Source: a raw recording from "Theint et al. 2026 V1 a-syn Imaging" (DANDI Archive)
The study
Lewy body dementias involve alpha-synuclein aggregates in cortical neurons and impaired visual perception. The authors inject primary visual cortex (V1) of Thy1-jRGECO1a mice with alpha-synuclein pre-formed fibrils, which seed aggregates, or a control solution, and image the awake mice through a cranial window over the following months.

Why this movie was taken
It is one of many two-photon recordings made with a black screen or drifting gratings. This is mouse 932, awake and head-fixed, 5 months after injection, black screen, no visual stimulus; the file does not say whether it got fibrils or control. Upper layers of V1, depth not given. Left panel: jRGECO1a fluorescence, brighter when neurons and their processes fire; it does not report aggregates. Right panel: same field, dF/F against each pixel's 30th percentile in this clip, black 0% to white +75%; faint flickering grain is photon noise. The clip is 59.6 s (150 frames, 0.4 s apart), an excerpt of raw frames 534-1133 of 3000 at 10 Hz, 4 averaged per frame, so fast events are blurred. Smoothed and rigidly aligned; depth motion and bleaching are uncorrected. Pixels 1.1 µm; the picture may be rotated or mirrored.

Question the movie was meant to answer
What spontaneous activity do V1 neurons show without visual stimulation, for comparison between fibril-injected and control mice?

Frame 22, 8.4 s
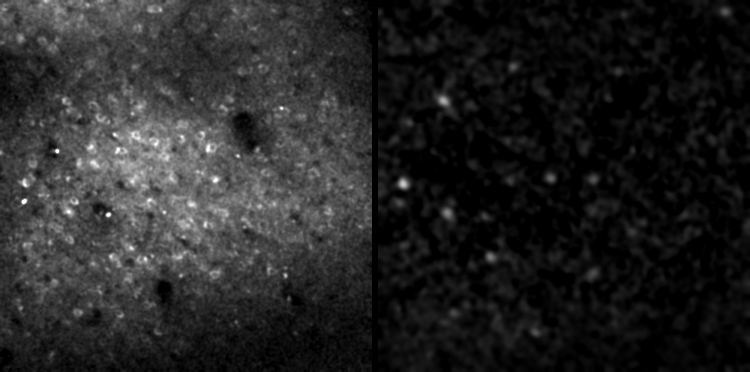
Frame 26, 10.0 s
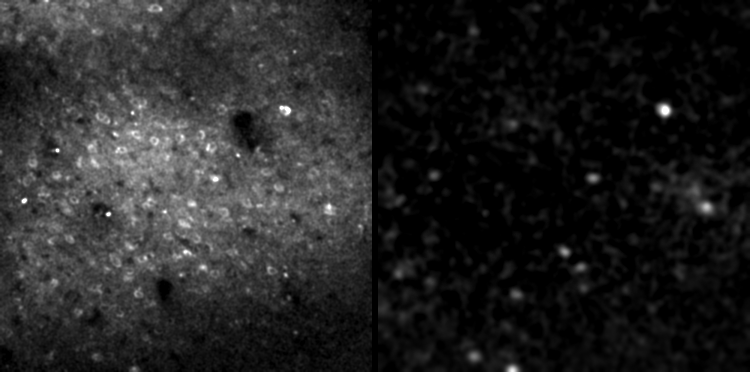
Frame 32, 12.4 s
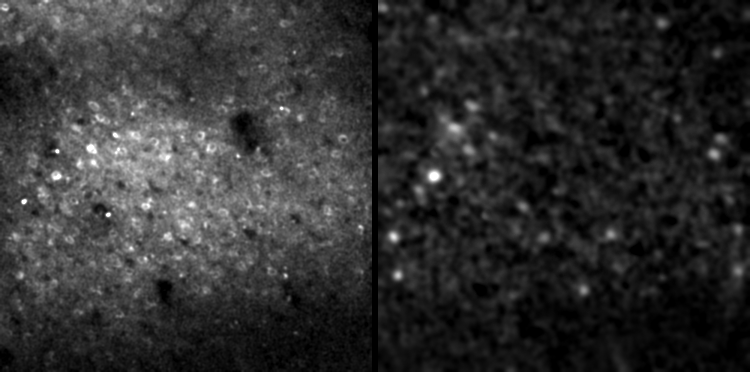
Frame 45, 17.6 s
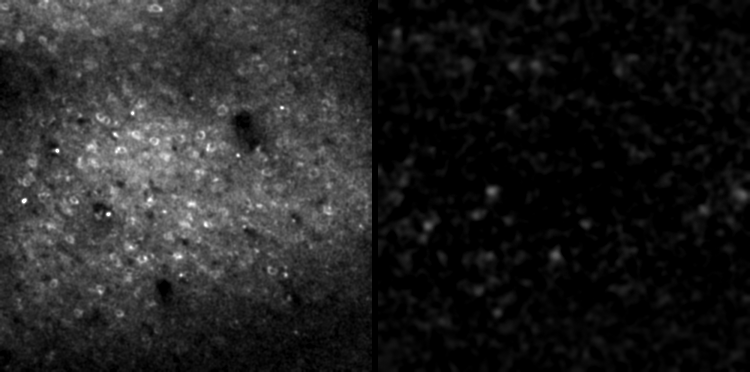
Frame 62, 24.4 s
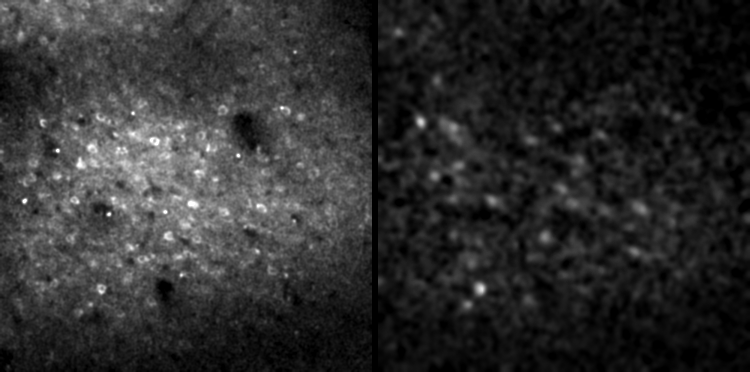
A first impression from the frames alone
A firing pattern from the start of the clip appears to return at its end. Seen: at 6.8 s the mid-field soma fires near the top of the range, with a weaker soma just below it, a small group diagonally below that, and an edge soma. At 59.6 s what look like the same four positions are up again, with the same strong and weak order in the middle pair, while the rest of the field is almost silent. The lower two members are also weakly up together at 16.8 and 28.8 s. The notes stress changing sets of cells and do not link these frames. Established: cortical circuits can reuse groups of neurons in spontaneous activity. Inference: this may be a recurring ensemble with shared or recurrent input. Chance overlap of very active cells is the main alternative, and I chose these frames after looking.

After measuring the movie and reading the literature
Same four cells light together twice, probably coincidence
In one mouse's visual cortex, the same four cells or cell spots lit up together twice in a one-minute recording, but they showed no tendency to fire together at other times, so a coincidence noticed afterwards is the likeliest reading, although a weak linked group is not excluded.

The decisive test, a quartet fixed in advance and counted over all 3000 raw frames, could not be run. What follows rests on 2 events in 1 movie of 1 mouse.

The resemblance is real. All 4 of 4 places match within about 3 px between frames 18 and 150, and difference images show the same bodies: a ring-shaped soma, a double body below it, a soma with a process, and a signal cut by the field edge. These are the only 2 of 150 frames in which all four exceed z 3, though two are close to that line at the end. Shift, saturation and sharpness are ordinary and frames are not repeated. Smoothing and averaging would not create four matching somata, but averaging hides fast order, and the excerpt stops at the second event.

The two events differ. First the lower soma leads and the edge cell is strongest; later the edge cell comes last at about a third of its earlier size, and another cell, silent before, is strongly active. The partial repeats at 16.8 and 28.8 s are not joint events (0 of 2).

A linked group might also show coupling elsewhere. With both episodes left out, the four cells correlate at 0.034, against 0.040 for random active quartets (P=0.51); a single planted repeat is found in 97.5% of runs. In the same mouse's gratings movie, registered at 0.98, the quartet never co-fires (P=0.19). The diagonal and edge cells share one event there, but 37 other regions were active and 5.5% of pairs equal their correlation.

Chance of such a pair anywhere: 9.5% of rate-preserving shuffles. Outside the brightest cell, the pixel match is within the shuffled range (P=0.83).

Evidence against my reading: the full pixel match, brightest cell included, beat all 300 shuffles; three equally good frame pairs exist where 0 of 2000 shuffles gave three; frames 16 and 17 also match frame 150 in automatic regions. So activity in this clip repeats more than independent cells would, from arousal, movement or circuitry, none of which was tested.

I put coincidence noticed afterwards at about 75%, a weak ensemble or shared input at 20%, and imaging artefact at 5%. Recurring spontaneous ensembles in awake mouse V1 are already established with surrogate tests (PMC8376248), so nothing is left as new. The source paper could not be opened and the injection group is unknown, so nothing here bears on synuclein.

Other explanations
1. Recurring ensemble or shared input (about 20%, including a common arousal signal, which cannot be separated: no behavioural record). For: the measurements listed as against chance; C and D share one strong gratings event (f27, z 7.8 and 8.5; r 0.29, no shift as high). Against: 5.5% of other active pairs equal that r, it falls to 0.10 without that event, and 37 other ROIs were active then; no held-out coupling; different order, D strength and an added cell; the match outside A is within the tile-shuffle range.
2. Motion, depth or display artefact (about 5%). For: movement probably makes other repeating pictures here; f23 has the lowest sharpness and f103, f25 and f146 are also low in the ranking or (f25) in the ten-lowest list with f146 and f103; f23 shows dark holes at bright structures. Against: f18 and f150 have near-median sharpness, <=0.3 px shift and ring-shaped soma signals. B and C at f150 are near z 3, so some noise may contribute.

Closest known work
Nearest: PMC8376248 (passages opened), Perez-Ortega et al. 2021: spontaneous ensembles in layer 2/3 of awake mouse visual cortex recur within and across sessions. Same: area, awake two-photon imaging, repeated spontaneous coactivity. Differs: GCaMP6, 5-minute sessions over weeks, functional links must beat circular-shift surrogates and frames must pass a Jaccard threshold; 0.8 stable ensembles in shuffled data against 2.8 in real data. Nothing is left as new here: if real, ours would be a weaker two-event case of the same thing.
PMC8643497 (passages opened): alpha-synuclein fibril-seeded mice, awake somatosensory imaging; pairwise correlation raised during whisking, not in stationary epochs. Differs: striatal injection, other area, no recurring quartet.
PMC11015011 (search result only): V1 ensembles under visual stimulation.

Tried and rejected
Whole-population similarity: pair 18-150 ranks 62 of 10,153, and 93% of shuffles contain a pair as good; without the four cells, rank 560. Overlap at z 2 and 2.5: 1215 and 86 real pairs as good, shuffle means 1066 and 11, so the real clip exceeds shuffles there too. Automatic-ROI scan: 18-150 itself scores 2-3 cells, cosine 0.28-0.31, below the 0.39 criterion, but 16-150 and 17-150 pass; its C ROI lay 9.4 px off, so it under-counts. The same scan found 16 and 15 qualifying pairs in this clip against shuffle means of 0.4-0.5, 73 and 77 against 2-5 in the gratings movie, and 0, 0 and 2/1 in the other mice: overall repeats above chance, cause (stimulus, arousal, movement) not resolved. Pixel match with A masked, finer filter: rank 20 of 9870; coarser tile version: rank 50. Strong repeats 23, 75, 103, 40, 63 were not promoted: f23 and f103 have low sharpness, while 40, 63 and 75 are nearer the median and unresolved. 'Artefact' here means a post-hoc selection effect, not an imaging fault. A first registration script failed and was redone.

